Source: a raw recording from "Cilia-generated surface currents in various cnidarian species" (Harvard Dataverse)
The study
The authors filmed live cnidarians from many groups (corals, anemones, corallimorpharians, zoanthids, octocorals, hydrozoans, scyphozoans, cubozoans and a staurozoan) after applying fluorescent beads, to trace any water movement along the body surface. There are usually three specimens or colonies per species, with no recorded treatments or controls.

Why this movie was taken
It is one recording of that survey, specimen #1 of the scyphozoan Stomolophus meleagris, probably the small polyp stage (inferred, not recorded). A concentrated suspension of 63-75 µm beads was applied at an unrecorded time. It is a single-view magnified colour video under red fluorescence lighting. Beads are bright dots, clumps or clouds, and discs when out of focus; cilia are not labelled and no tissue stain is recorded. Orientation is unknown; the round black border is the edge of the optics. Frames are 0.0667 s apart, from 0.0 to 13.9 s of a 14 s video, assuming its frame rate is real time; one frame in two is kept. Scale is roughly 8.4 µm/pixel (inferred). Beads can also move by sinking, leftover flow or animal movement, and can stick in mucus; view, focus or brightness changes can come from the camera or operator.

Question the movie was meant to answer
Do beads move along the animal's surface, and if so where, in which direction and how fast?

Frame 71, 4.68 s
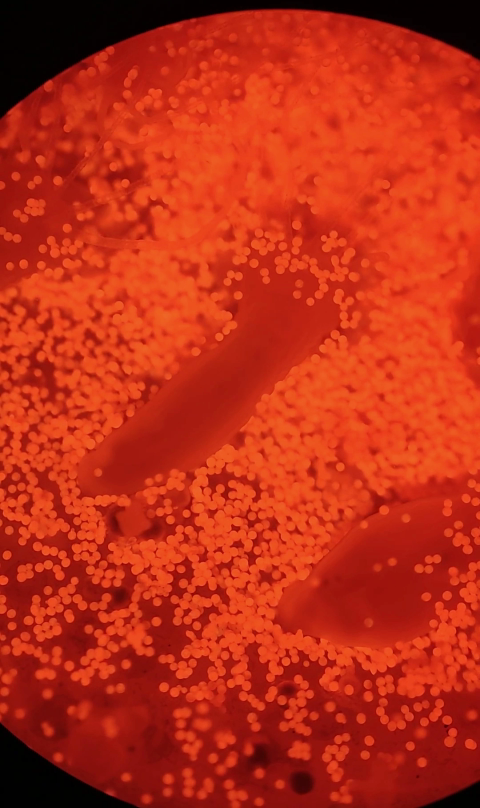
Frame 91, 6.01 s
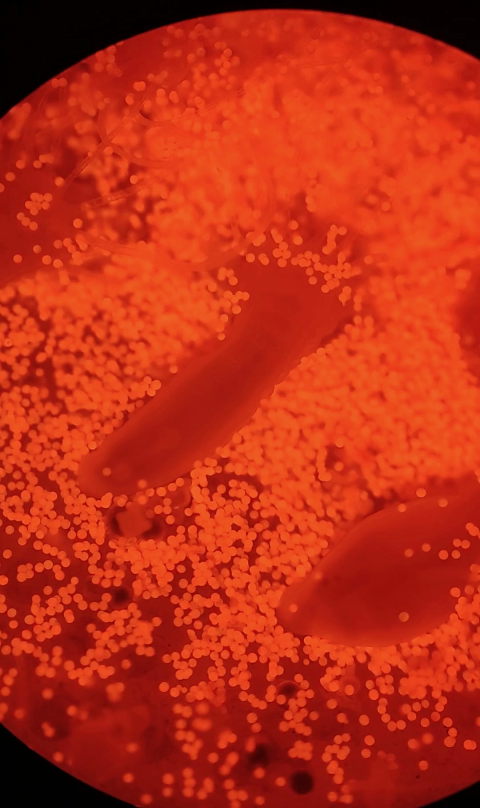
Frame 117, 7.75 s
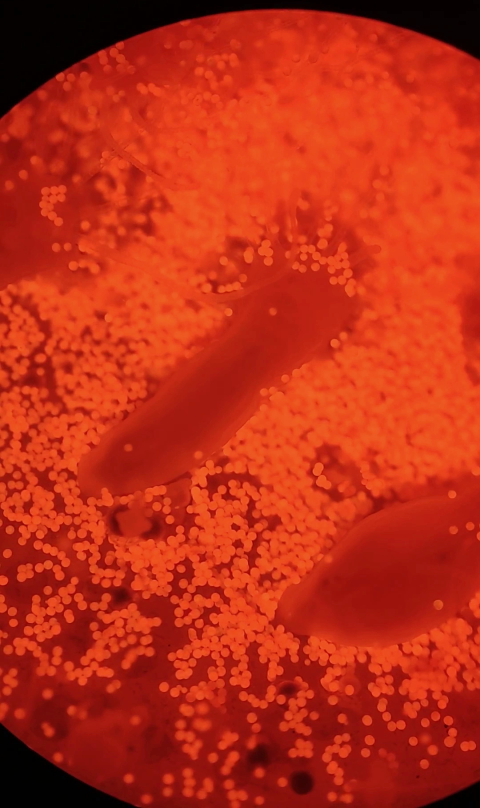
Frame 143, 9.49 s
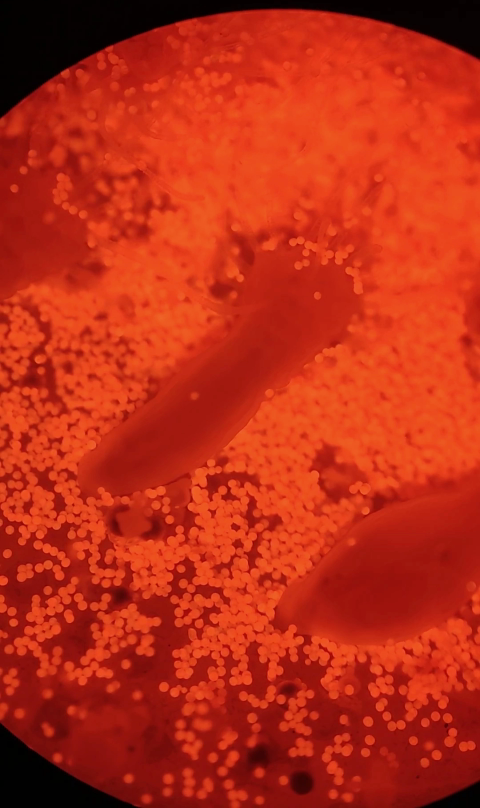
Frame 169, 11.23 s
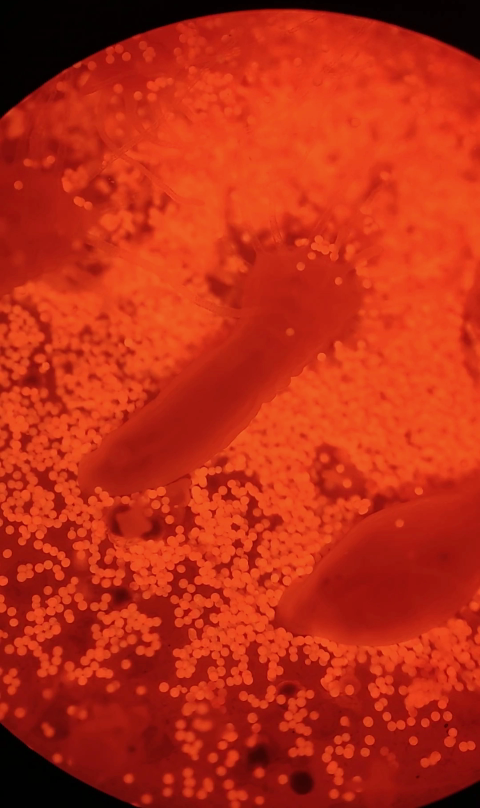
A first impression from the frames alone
A nearly stalled bead near the lower polyp's base accelerates several-fold along the body. Seen: a bead sits almost still on the upper rim near the narrow end at about 4.7-5.2 s and was probably already there from about 2.7 s. It then creeps and speeds up smoothly, from roughly 0.03 mm/s to about 0.1 mm/s near 7-8 s and a plateau near 0.2-0.25 mm/s after about 10 s (contact-sheet estimate, scaled to bead size). The body outline and floor beads stay fixed. Earlier notes give this base-to-mid-body acceleration only for the central polyp. A second body repeating it, while the drift is almost motionless, makes fading stir-up flow a poor cause. Inference: speed that rises steadily with distance from the base suits an accelerating surface flow over a ciliated column. A bead slowly lifting out of the boundary layer or freeing itself from mucus could look the same. The central basal bead begins moving at roughly the same time, so time and position are not fully separated.

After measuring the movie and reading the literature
A stalled bead joins a polyp's surface current
A plastic bead near the foot of a jellyfish polyp nearly stopped and then sped up about twenty-fold, but two other beads passed within two bead-widths at full speed and this bead was changing depth while it stalled, so its speed-up is weak evidence for a slow zone at the polyp's base.

Polyps of this jellyfish are reported to carry water from foot to mouth along their surface (PMC13111671). The first reader saw one bead stall near the foot of the lower polyp and then accelerate, and inferred a current that strengthens with distance from the foot.

The decisive tests, bead height by side view and a second bead through the exact stall point, cannot be run here. A systematic test of speed against blur in the two comparable recordings found no relation, with very few tracks. The cause is therefore unsettled.

The motion is real for this one bead. It slows from 75 to 12 um/s by 4.5 s, passes 100 um/s near 7 s and levels near 250 um/s after 10 s. Floor and camera are still.

Two results count against a simple slow base. Two tracked beads passed within about 140 um at roughly 215 um/s while the target made 12-51, and a third crossed the narrow end at 208-344 um/s during its creep. The target also changed depth: its fitted width fell from 4.2 to 3.2 px through the stall at constant total light. I favour a bead settling into the current (about 45%).

Several results count against that. The rise from 27 to 98 um/s occurred at constant blur. Of eight hand-followed slow-then-fast beads, five sharpened before or through the slow phase, but only two did so clearly while speeding up, and three, including the central basal bead, kept constant blur. Along the upper rim the target's speed matches that of earlier beads, and central-polyp beads are slow at the base both early and late. A positional gradient exists; what this bead cannot show is that it reaches near zero at the foot of the lower polyp.

Single-view projection could itself produce the stall: a bead climbing the steep shoulder toward the camera would seem to stop and would change focus (about 15%). Averaging is not involved, since this is one raw track; frame thinning to 15 per second is fine enough for these speeds. Release from mucus remains open.

Repeats come from two recordings both numbered specimen 3, perhaps the same polyp, so they are not independent. Specimen 2 was viewed but not tracked.

Nearest in print is the source paper, which has the current but, in the passages read, no speed profile; black corals show faster flow close to ciliated tissue (PMC13319206). What remains is modest: a likely foot-to-column speed gradient, and a caution that 63-75 um beads changing depth can exaggerate it.

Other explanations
1. Position alone (the first reader's reading), about 20%. For: rim speeds agree within about 20% with earlier beads from x=338 px on (5 of 5 listed points up to x=403); B and C go from 119-132 to about 190-250 um/s at steady blur; Q2 and Q7 rise from about 50-70 to above 200 um/s at steady blur; central polyp slow at the base and about 390-670 um/s mid-column early and late; the target's first speed-up is at steady blur. Against: beads B and C beside the stalled bead were fast; S2, Q3 and Q4 stall over mid-body.
2. Projection, about 15%: the bead climbed the steep shoulder where the narrow end meets the column, so motion toward the camera looked like a stall and changed its focus. For: refocusing falls within the stall; B and C also dip to 119-132 um/s near there. Against: their dip is far smaller; S2 and Q4 stall over mid-body.
3. Held in mucus or the notch, then freed, about 12%. For: it sat at the notch; start-up at constant blur. Against: it refocused while supposedly held.
4. Under tissue or in the gut cavity, about 5%. Late light (1732-2250) lies in the range of other body beads (1462-3117); light is conserved early by Gaussian fit only.
5. Fading stir-up, camera or joined tracks, about 3% together.

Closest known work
Nearest, PMC13111671 (opened, passages): same dataset and species, same foot-to-mouth direction. Left over: a position-resolved speed profile and the mixing of bead height with speed, neither seen in the passages read.
PMC13319206 (opened, passages): black corals; tracers fastest close to ciliated tissue, averages 271 and 341 um/s, with vortices. Same: speed depends on distance from the surface, similar size. Differs: other animals, small tracers, no foot-to-mouth profile.
PMC7200650, PMC5510807, PMC5510810 (not opened; openings only): ciliary vortices over coral; bead motion over airway cilia.

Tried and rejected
My first draft gave settling about 70% and called the finding an artefact; the finer blur series shows the first speed-up at constant blur, so this was lowered. Axial binning of all lower-polyp beads is contaminated late by stationary rim and floor beads. Seeds D (before frame 76), E and G were unreliable; D was re-tracked as crosser 1; crosser 2 and G failed there. Aperture photometry before frame 129 failed its background filter. The radius-7 fit at frames 21-30 failed (sigma 11). S1 could not be followed automatically and was re-fitted about hand-read waypoints. Scale for specimen 3 rfp is unknown: I used 6.4 um/px for other2, which belongs to specimen 2; ratios are safe, absolute speeds there are not. Searches found no scyphozoan polyp flow profile.

